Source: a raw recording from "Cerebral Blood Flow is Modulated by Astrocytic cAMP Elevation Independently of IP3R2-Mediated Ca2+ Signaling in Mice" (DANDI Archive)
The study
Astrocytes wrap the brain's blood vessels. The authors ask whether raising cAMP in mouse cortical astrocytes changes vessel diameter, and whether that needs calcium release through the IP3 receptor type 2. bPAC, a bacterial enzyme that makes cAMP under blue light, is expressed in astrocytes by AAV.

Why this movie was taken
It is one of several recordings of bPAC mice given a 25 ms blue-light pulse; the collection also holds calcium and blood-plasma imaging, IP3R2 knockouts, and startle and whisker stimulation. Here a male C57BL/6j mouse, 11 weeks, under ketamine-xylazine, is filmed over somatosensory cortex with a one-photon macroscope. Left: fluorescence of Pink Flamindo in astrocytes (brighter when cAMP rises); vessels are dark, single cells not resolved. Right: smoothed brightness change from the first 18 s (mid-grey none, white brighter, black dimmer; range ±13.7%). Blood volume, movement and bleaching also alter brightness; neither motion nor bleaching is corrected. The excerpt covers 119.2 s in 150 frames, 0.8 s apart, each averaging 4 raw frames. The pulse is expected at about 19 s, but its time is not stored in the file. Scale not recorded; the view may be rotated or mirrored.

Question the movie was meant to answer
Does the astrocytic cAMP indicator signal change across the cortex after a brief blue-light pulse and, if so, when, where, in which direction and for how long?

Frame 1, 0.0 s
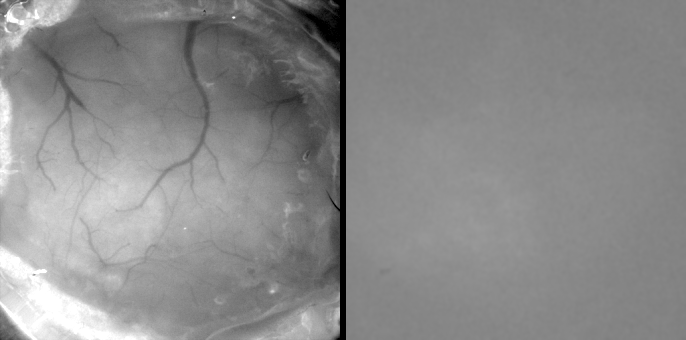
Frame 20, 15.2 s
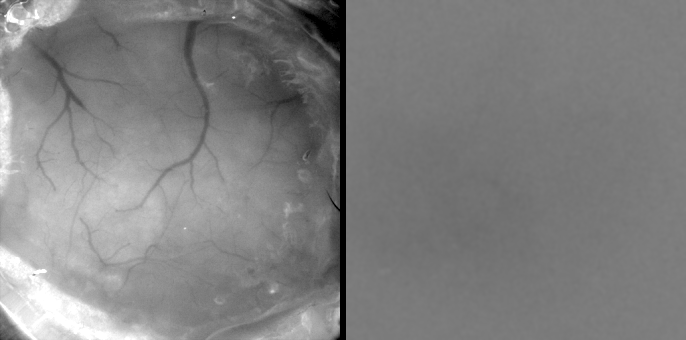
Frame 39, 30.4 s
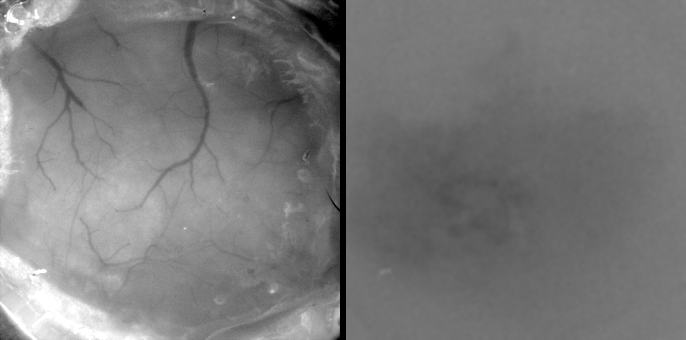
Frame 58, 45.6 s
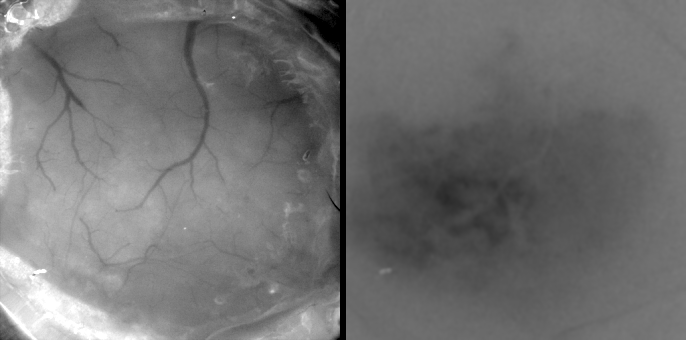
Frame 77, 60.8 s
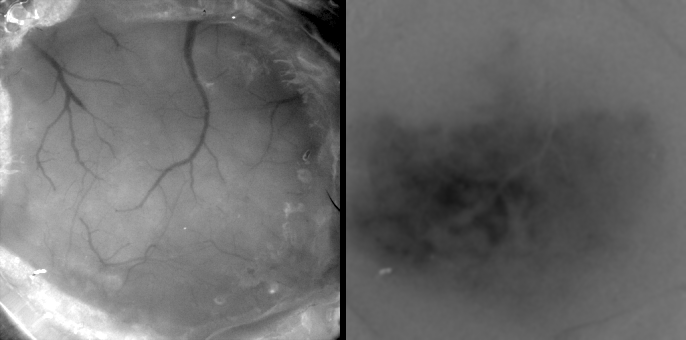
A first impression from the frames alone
A small transient halt in dimming near the expected pulse, probably astrocytic cAMP, is hidden by the baseline decline. Astrocytes probably raise cAMP briefly. Between 16.8 and 23.2 s the change map barely darkens, then deepens clearly by 27.2 s. The measurements in the notes put the rise at 0.4-0.9% above trend in central cortex and 0.3-0.4% outright in upper cortex, peaking near 24 s and gone by about 41 s. A build-up over 4-5 s suits an enzyme making cAMP better than direct photoactivation of the indicator. A fall in blood volume would look the same, and the pulse time is not stored.

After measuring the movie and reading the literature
Expected cAMP flash response hidden under fading baseline
The short pause in dimming is a real brightening of about 1% near the expected blue-light pulse, with the same time course as the plain response in four of four sister recordings, so it is most likely the light-driven cAMP signal the experiment was designed to produce, masked here by unusually strong fading.

The movie is dominated by a 12% loss of light in central cortex, which hides the experiment's result. The first reader suspected a small cAMP rise near the expected pulse. The rise is there; that it is cAMP is an inference, because no recording without bPAC, none without a pulse and no haemoglobin measurement could be opened.

Traces stop falling at about 18.4 s and fall again after 24 s. Above a baseline fitted without this window, central cortex rises by 1.0-1.2% and upper cortex by 0.55-0.7%, peaking at 24 s. Edge reference areas show no bump then. After reference subtraction the central bump scores 0.62 against -0.20 +/- 0.06 at later times, injected transients are recovered, and 30 of 30 cortical tiles exceed their own later maximum. Against this, the outright rise by itself is within the range of other times. Image motion is negligible, and averaging or smoothing could blur but not create the bump.

The decisive evidence is repetition in 5 of 5 pulse movies, from three vessel fields. Half-rise is at 20.8-21.6 s, peak at 22.4-26.4 s and half-fall at 30-34 s; time courses correlate at 0.93-0.99. The same mouse's other recording has a response map that matches the change of slope here at r = 0.90, or 0.87 after removing the decline map. One of eight later offsets also gave 0.71, in windows overlapping the response's tail.

Build-up over seconds and decay over 10-15 s suit an enzyme that stays active briefly after light; bPAC fades with a constant of about 10 s in oocytes. Pink Flamindo brightens with lit bPAC in HeLa cells and little without it, the nearest known result opened. Direct photoactivation should be largest at the pulse, yet most of the rise comes later. A fall in blood volume should brighten vessels more than tissue; vessels respond slightly less, though a purely capillary change is not excluded.

This is the planned response of the experiment. The source paper could not be read, but its title and the record describe this assay. The useful message is practical: the recording is a responder once its fading is removed. The fading, seen in this movie alone, is a sharp-edged mosaic that persists as lower brightness in the other recording (r = 0.97). Bleaching is the simplest account; relaxation of high resting cAMP is untested.

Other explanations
(1) Direct blue-light effect on the indicator or other fluorescence, about 5%. Untested in vivo here. Against: it should be largest at the pulse, whereas only 4-26% of the peak is present at 19.2 s and 26-48% at 20.0 s, the peak coming at 22.4-26.4 s; little effect in bPAC-free HeLa cells. A small component is not excluded.
(2) Fall in blood volume, about 4%. Untested directly. For: 560 nm excitation is absorbed by haemoglobin (established knowledge), and the recovery time would fit. Against: vessels should brighten more than tissue, but the local vessel-minus-tissue residual in the main movie is -0.034, outside its later range of -0.009 to 0.024 and of opposite sign; it is -0.053 to -0.001 in the other four. A crude trunk-vessel absorption measure is 1.646 before and 1.619 during, within its SD of 0.029. A capillary-only fall would escape both tests.
(3) Lamp or camera fluctuation, under 1%. Against: absent in the reference areas here and survives reference subtraction in all five movies.
(4) Chance wobble or fitting artefact, under 1%. Against: later-time nulls, injected transients and repetition.

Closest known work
Nearest opened: PMC5544736. Pink Flamindo brightens rapidly when bPAC is lit in HeLa cells and little without bPAC; astrocytic cAMP is imaged in vivo with drugs. Same indicator and enzyme; differs in that the bPAC test was in cultured cells. What is left, the same response in cortical astrocytes in vivo, is the source study's own assay, so nothing new in kind remains.
PMC8522238 (opened at passages): bPAC activity decays with tau about 10.1 s in oocytes and has some dark activity; different system.
PMC6981284 (opened at passages): Pink Flamindo in cortical astrocytes in vivo rises up to about 15% with noradrenergic axon stimulation; different trigger, two-photon.
PMC10487464 (opened at passages): similar thinned-skull macroscope and blue LED with astrocytic Opto-alpha1AR; vessels and calcium, not cAMP.
PMC12554215 (abstract only): red-light DdPAC in cortical astrocytes; different enzyme and readout.

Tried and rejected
Pixel-scale mosaic in the residual map: set aside, as it correlates at fine scale with the curvature of the local decline (0.44), so the baseline fit contaminates it. Vessel narrowing: the absorption measure drifts steadily through the clip (1.646 to 1.487), confounded by fading of the surround; not interpreted. Smaller percent response than in the sister recording (1.04 against 1.50% in the same fit): not read as weaker cAMP, since the central raw rise is about equal (57 against 59 units). This equality depends on the fit: other baselines give 55 against 44, and outside the centre it is about 23 against 34 on the right and 25 against 26 in upper cortex. The first script run on the other movies failed and was rerun.

